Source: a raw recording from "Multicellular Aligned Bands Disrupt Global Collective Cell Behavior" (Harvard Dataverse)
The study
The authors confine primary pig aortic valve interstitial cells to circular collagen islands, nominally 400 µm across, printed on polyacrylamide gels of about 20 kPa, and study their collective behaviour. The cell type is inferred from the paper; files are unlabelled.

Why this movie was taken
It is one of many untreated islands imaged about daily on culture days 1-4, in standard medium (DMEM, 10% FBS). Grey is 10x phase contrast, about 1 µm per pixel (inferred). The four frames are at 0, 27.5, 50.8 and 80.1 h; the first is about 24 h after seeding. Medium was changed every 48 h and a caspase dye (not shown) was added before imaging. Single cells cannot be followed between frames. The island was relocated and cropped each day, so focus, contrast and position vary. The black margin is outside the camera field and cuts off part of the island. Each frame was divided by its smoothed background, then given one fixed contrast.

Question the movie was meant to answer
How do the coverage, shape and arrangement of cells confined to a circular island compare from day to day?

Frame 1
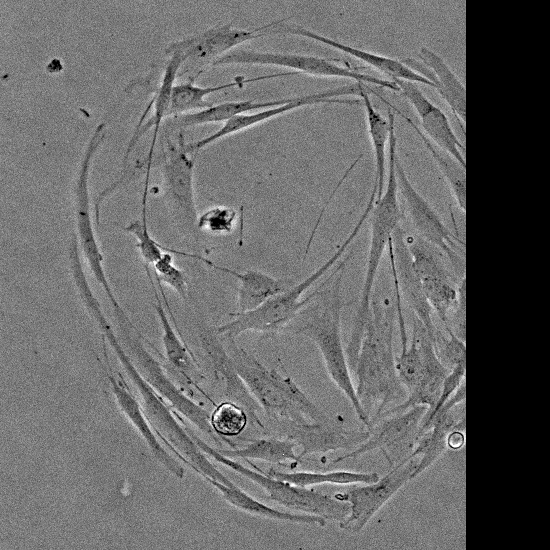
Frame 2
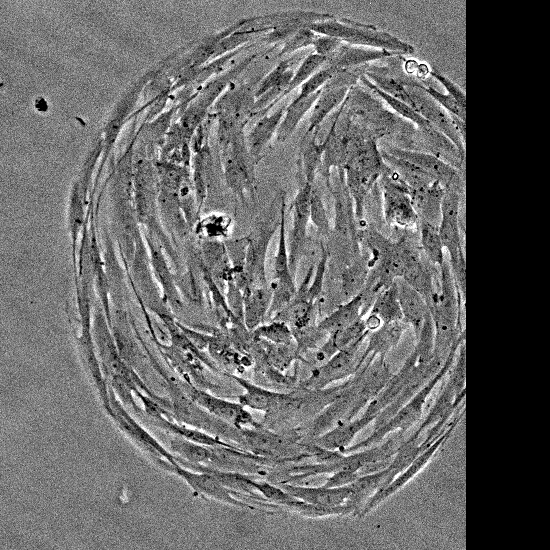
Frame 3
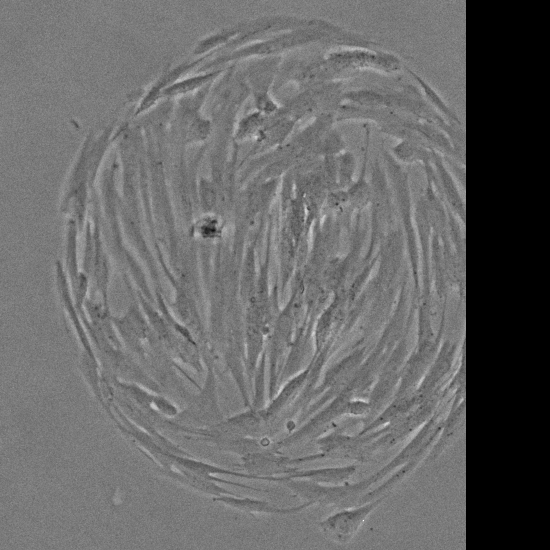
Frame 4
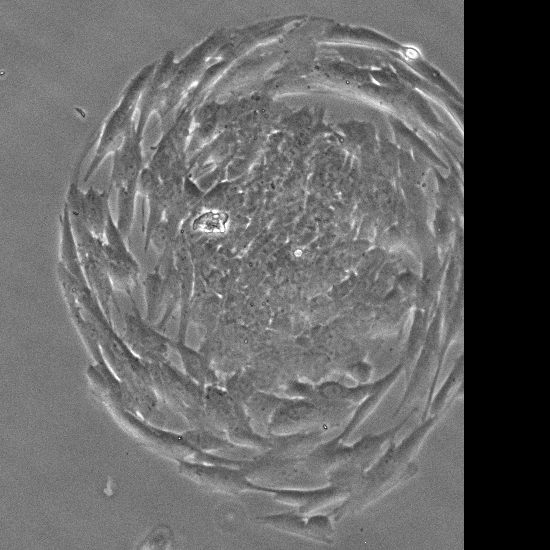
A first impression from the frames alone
The upper alignment mismatch may be inherited from where founder cells met at 0 h. Frames: at 0 h, spindles running roughly along the rim meet near-vertical cells at a steep angle at the gap's upper corner. At 27 h, cells converge in a chevron whose apex has, by eye, nearly the same offset from the fixed interior particle (about 10-20 image pixels apart). The near-vertical 0 h cells beside the gap also roughly match the later core axis. Established: a disc with edge-aligned spindle cells needs total charge +1, commonly two half-integer defects, but a circle does not set their angular position. Inference: early cells may have acted as a template, so later divisions and neighbour alignment amplified an accidental arrangement. The earlier notes called the 0 h interior mixed and did not make this link. One island could match by chance.

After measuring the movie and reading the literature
One alignment fault matches day 1; partner doesn't
On one round island of valve cells, a spot where differently oriented cells met on day 1 lies about 20 µm from one of two alignment faults on day 2, but the other fault does not match, and in 3 of 4 islands (not this one) the day-1 pattern resembles its own day-2 pattern more than any other island's.

Valve interstitial cells on a round island lie along its rim, so alignment inside must break somewhere, usually at two comet-shaped faults. Theory and earlier experiments explain how far from the centre these sit (PMC8767198); a circle leaves their angle free. The first reader proposed that the upper fault here was inherited from where early cells met.

First, what speaks against it. Only one of two faults matches. The lower fault moves 140 px from day 1 to day 2, no better than most random rotations, and another 84 px by day 3. Interior agreement between days 1 and 2 is 0.34, and another island's day 1 does as well (0.35). The matching corner was chosen by eye; using all automatically found day-1 faults, a quarter of rotations match as well in angle. The tests that would decide the cause, following cells, divisions and matrix, cannot be run on daily frames, and sister islands from the same field were not available.

What is seen: fixed marks register the frames within a few pixels. The 27 h apex is a +1/2 fault at every smoothing from 14 to 32 px, 20 px from the 0 h corner and at the same 73 degrees. The near-vertical cells beside the gap keep their axis: 99, 89 and 81 degrees.

Across four islands, each day 1 predicts its own day 2 better than the others' on average (0.60 against 0.09, best of 24 permutations), and this survives masking empty gel, three smoothings and 60 of 60 shifts of the fitted circle. Own day 2 is the best match in 3 of 4; the exception is this island. Both faults stay within 22 px in 1 of 4 (island 11). By axis alone, and from day 1 to day 3, the rank is only 2 of 24. Days 2 to 3 are steadier (0.84).

I had thought persistence followed coverage. Measured coverage does not support that: this island is the only one with a clear gap, but island 11 is not the fullest. Background gel shows weak day-to-day agreement too; its texture is much less coherent than the cells, so it is unlikely to explain the pooled result, though it was not subtracted.

Luck for this corner and a shared substrate direction remain possible. In myoblasts, matrix alone restores faults at the same places (PMC13594122). What is left is modest: early layout may bias later fault angle in these four islands. The source paper could not be opened; its archive record says nothing on inheritance.

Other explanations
1) Coincidence plus selection of this corner, about 40% for this match. For: hand-picked; geometry fixes the radius; 25% of rotations match automatically; the lower fault fails. Against: 1% by rotation for the eye-picked corner; local axis kept.
2) A fixed cue (print irregularity, gel, flow, stage direction), 15-20%, not excluded. For: day-3 axes 77, 87, 114, 157 deg, three within 37 deg; axis rank 2/24. Against: 3-2 differs. The needed test, sister islands in one field, cannot be run.
3) Rim alignment alone. Unlikely for the pooled effect: at r<0.45R own 0.60, others -0.06. Not excluded for the main island.
4) Registration, background or processing. Marks agree and the apex is stable. Gel outside the islands also shows day 1-2 agreement in three movies (0.25-0.52; main -0.44), so fixed background texture could add slightly; but its coherence is 0.09-0.15 against 0.42-0.70 inside and its gradient energy is 3-27 times lower. The contribution was not subtracted.
5) Matrix from early cells pins faults. Shown in myoblasts (PMC13594122); untested here.

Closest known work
Nearest, PMC13594122 (passages opened): primary myoblasts; faults become stationary, and after stripping, reseeded cells rebuild them at the same places on the remaining matrix. Same: persistence and templating of fault positions. Differs: matrix tested directly, other cell type, not sparse founders on a disc. What is left as new: only whether the pre-confluent layout forecasts fault angle in confined valve cells, seen in 3 of 4 islands by director and not in the main one.
PMC8767198 (passages opened): two +1/2 faults in a disc at an energy minimum, reviewing Duclos and colleagues. Same: number and radius. Differs: the passages read do not address what chooses the angle or memory.
PMC10019763 (passages opened): C2C12 sheets; most +1/2 faults move, a fraction stay. Differs: unconfined, after confluence.
PMC5789434 (abstract only): confined nematics, +1/2 faults near the boundary.
PMC10372565, PMC7719137 (abstracts only): fibroblast patterns; no day-1 prediction seen in the abstracts.

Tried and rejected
Day-1 coverage as the driver of persistence, first judged by eye: rejected after measuring. The first texture threshold was too generous (0.83 main, 0.99-1.00 others). Automatic faults in the 0 h gap: interpolation over empty gel. Sigma 10 px: false pairs. Some automatic debris matches in 14-2, 11 and 3-2 and day-4 matches unreliable; only consistent small shifts used, day 4 left out. Sister islands unavailable. Live tracking, division and matrix tests are impossible with daily frames.

